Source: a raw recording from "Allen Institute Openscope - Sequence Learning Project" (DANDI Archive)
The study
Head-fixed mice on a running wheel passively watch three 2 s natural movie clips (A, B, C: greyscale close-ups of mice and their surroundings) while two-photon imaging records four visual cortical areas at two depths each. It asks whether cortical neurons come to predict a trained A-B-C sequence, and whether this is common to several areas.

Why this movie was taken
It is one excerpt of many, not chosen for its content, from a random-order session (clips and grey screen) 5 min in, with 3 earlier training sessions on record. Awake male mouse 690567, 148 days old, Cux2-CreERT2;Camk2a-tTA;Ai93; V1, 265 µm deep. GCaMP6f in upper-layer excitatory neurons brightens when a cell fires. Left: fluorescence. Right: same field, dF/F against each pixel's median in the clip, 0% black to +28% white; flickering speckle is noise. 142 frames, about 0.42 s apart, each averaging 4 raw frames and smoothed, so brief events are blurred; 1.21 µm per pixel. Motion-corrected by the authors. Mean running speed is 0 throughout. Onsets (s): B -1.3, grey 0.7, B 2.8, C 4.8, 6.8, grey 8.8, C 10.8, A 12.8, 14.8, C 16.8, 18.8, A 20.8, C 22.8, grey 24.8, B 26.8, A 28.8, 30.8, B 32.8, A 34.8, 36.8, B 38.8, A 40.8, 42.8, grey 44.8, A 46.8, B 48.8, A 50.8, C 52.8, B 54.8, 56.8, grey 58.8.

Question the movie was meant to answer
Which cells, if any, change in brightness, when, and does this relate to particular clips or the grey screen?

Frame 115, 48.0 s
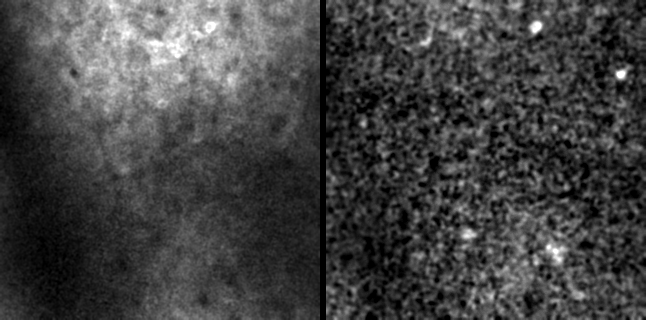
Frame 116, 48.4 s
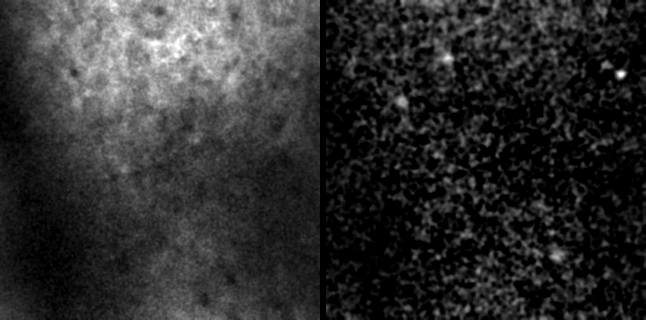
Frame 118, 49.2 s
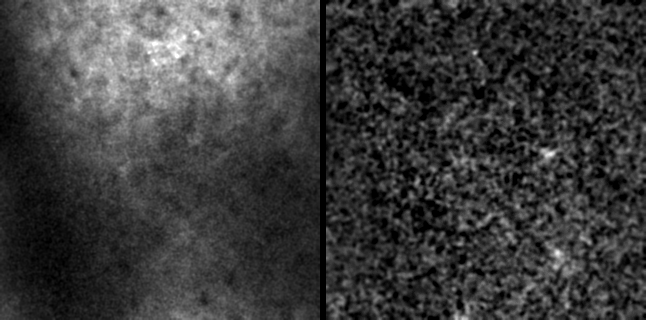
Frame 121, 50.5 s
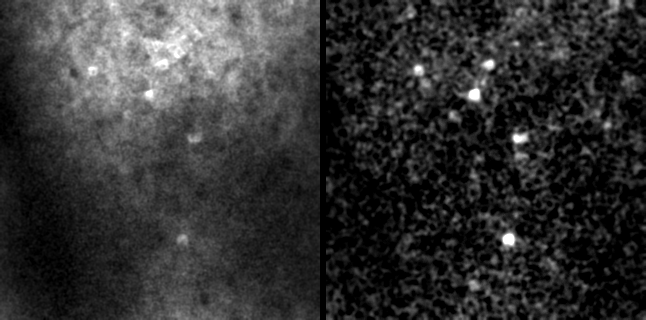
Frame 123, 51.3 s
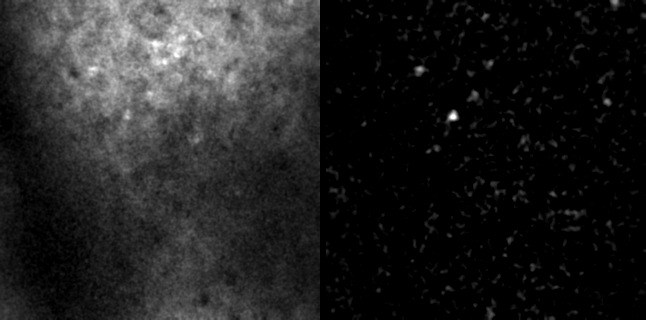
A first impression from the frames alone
A late-A group recurs in two successive A clips, which the notes did not link. Seen: the same three sites, judged by eye, are raised together at 48.0 s (1.2 s into A) and at 52.2 s (1.4 s into the next A). The top site is strong at 48.0 s and moderate at 52.2 s, the far upper-right one is strong then weak, and the lower-middle one is moderate then weak. None stands out at matching moments of earlier As (21.9, 30.3, 32.0 and 42.1 s). Inference: the late-B repetition is not unique. Clip-timed groups for both A and B may appear only after about 48 s, which fits a change in gain or state better than a special role for B. Against this, overall firing is higher then, there are only two repeats, and the top site is also active at 53.0 and 54.7 s in C.

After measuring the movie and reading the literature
Four cells join only two late clip showings
In a still, awake mouse, four cell-sized spots in visual cortex lit up together late in the last 2 of 11 showings of one film clip and in none of the 9 before; whether other cells stopped answering the clip in exchange is only weakly supported.

What could not be tested comes first: eye position and pupil are not available, and there are only two late showings of A, so the cause of the change is open.

The coincidence itself is real. With neuropil subtracted the three named sites reach z 5-10 at 48.0 and 52.2 s, the same point of two successive As, at the same places and with the size of cell bodies. They co-fire in 2 of 11 As and none of the 9 early ones. Cells picked at 48.0 s alone predict 52.2 s, 4 of 5 repeating; the fourth is marginal the first time. One member, the top site, is not A-specific.

Firing doubles after 48 s, and recurrence of three cells somewhere in that period is ordinary (P 0.07-0.11). Recurrence at a matched clip moment is less so: rate-keeping shifts give the observed three pairs in 0.2% of runs, but two of those are neighbouring frames of one B repeat, and one pair alone occurs in 5.5%. A week earlier, in the same field, one of three sites, the far-right one, again favoured A, in 2 of 6 showings. I read the group as clip-driven.

The reader suggested that clip-timed groups appear only late, through gain. Early As already resemble one another (0.107, against 0.023 for other clips), so clip timing is not new. Late As do not resemble early ones (0.024): the lowest of 55 pairs, and second lowest with the four cells removed; late B also gives the lowest value of 35. Pure scaling would not predict this. But without the four cells the late As are not specially alike over the clip (rank 28 of 55), and the apparent silencing of early responders is not significant (1 of 16 hits, P 0.09; best single cell, 6 of 9 then 0 of 2, P 0.18). A change of responding set is therefore about even odds, with raised excitability of sparse, unreliable cells as the main rival.

Could processing have produced it? Four-frame averaging and smoothing blur timing to about 0.4 s, so 'together' means within that. A median baseline over one minute hides steady responders. The 59 s excerpt may have cut a longer fluctuation, so 'late' refers to this excerpt only. Motion is small and no focal step appears, though frame 125 matches the median image less well than most. None of these readily makes four separate cell-sized spots recur.

Clip-matched groups are ordinary in the other movies; a late change is clear in 0 of 4. PMC9481246 already shows V1 movie responses changing with pupil size in a way that pure gain does not fit. What remains new is only the possibility that this happens within seconds in a still mouse.

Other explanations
(1) Pure gain/excitability increase. For: events per 6 s rise from 9-24 to 40-50 and mean fluorescence by about 2.4%; loss of early responders is not significant; a threshold could silence a group early. Against: early-late similarity sits at the different-clip baseline where a pure scaling should keep it. (2) Sparse unreliable responses, two lucky trials. For: n=2; held-out pair 28.8/30.8 also scored 1 of 16; the right cell answered only 2 of 6 As a week before. Against: late-window shift P 0.002. Rivals 1 and 2 together about 40%. (3) Chance coincidence at a higher rate: about 7%; one matched pair alone is 5.5%, and the sites were picked by eye after viewing. (4) Motion, focus, display: about 3%; shifts <=0.35 px, no focal step in block images, but frame-125 image correlation with the median is low for the clip (0.893 against mean 0.926, SD 0.010), which I did not explain. (5) Context: A followed B at 28.8, 34.8, 40.8 and 50.8 and only the last shows the group; A followed grey only at 46.8, so that is untested. (6) Running: speed is 0 throughout.

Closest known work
Nearest, opened: PMC9481246. In mouse V1, population similarity between repeats of a natural movie falls with pupil change, also within blocks, and the data favour independent mixing of stimulus and behaviour over a gain model. Same: repeats of a movie, change in which cells respond. Differs: Neuropixels, 30 s movie, pupil measured, mostly blocks over an hour apart. Also opened: PMC8397750, sparse movie episodes with gain changing over weeks; PMC8397766, movie response peaks gained and lost over weeks, not explained by eye movement; PMC7018721, trial-variable sparse patterns to static images; PMC10849505 (opening only), V1 sequence learning. Abstracts only: PMC8376248, PMC4534383, PMC13738441 (gaze explains most V1 variability in marmoset). Left as new: only that such a change might occur within seconds in a stationary mouse, on 2 late repeats of A and 3 of B.

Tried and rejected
Rejected: frame motion and focal step; slow indicator carry-over between As (sites return to baseline) and from the previous clip (result holds without the onset bin); context of B before A; running; 'clip timing exists only after 48 s' (early As already match each other, 0.107 vs 0.023). Tried and not supported: significant silencing of early-A cells (P 0.07-0.18, no power at z>4); late As alike beyond the four cells over the whole clip (rank 28 of 55); the late switch in four other movies.

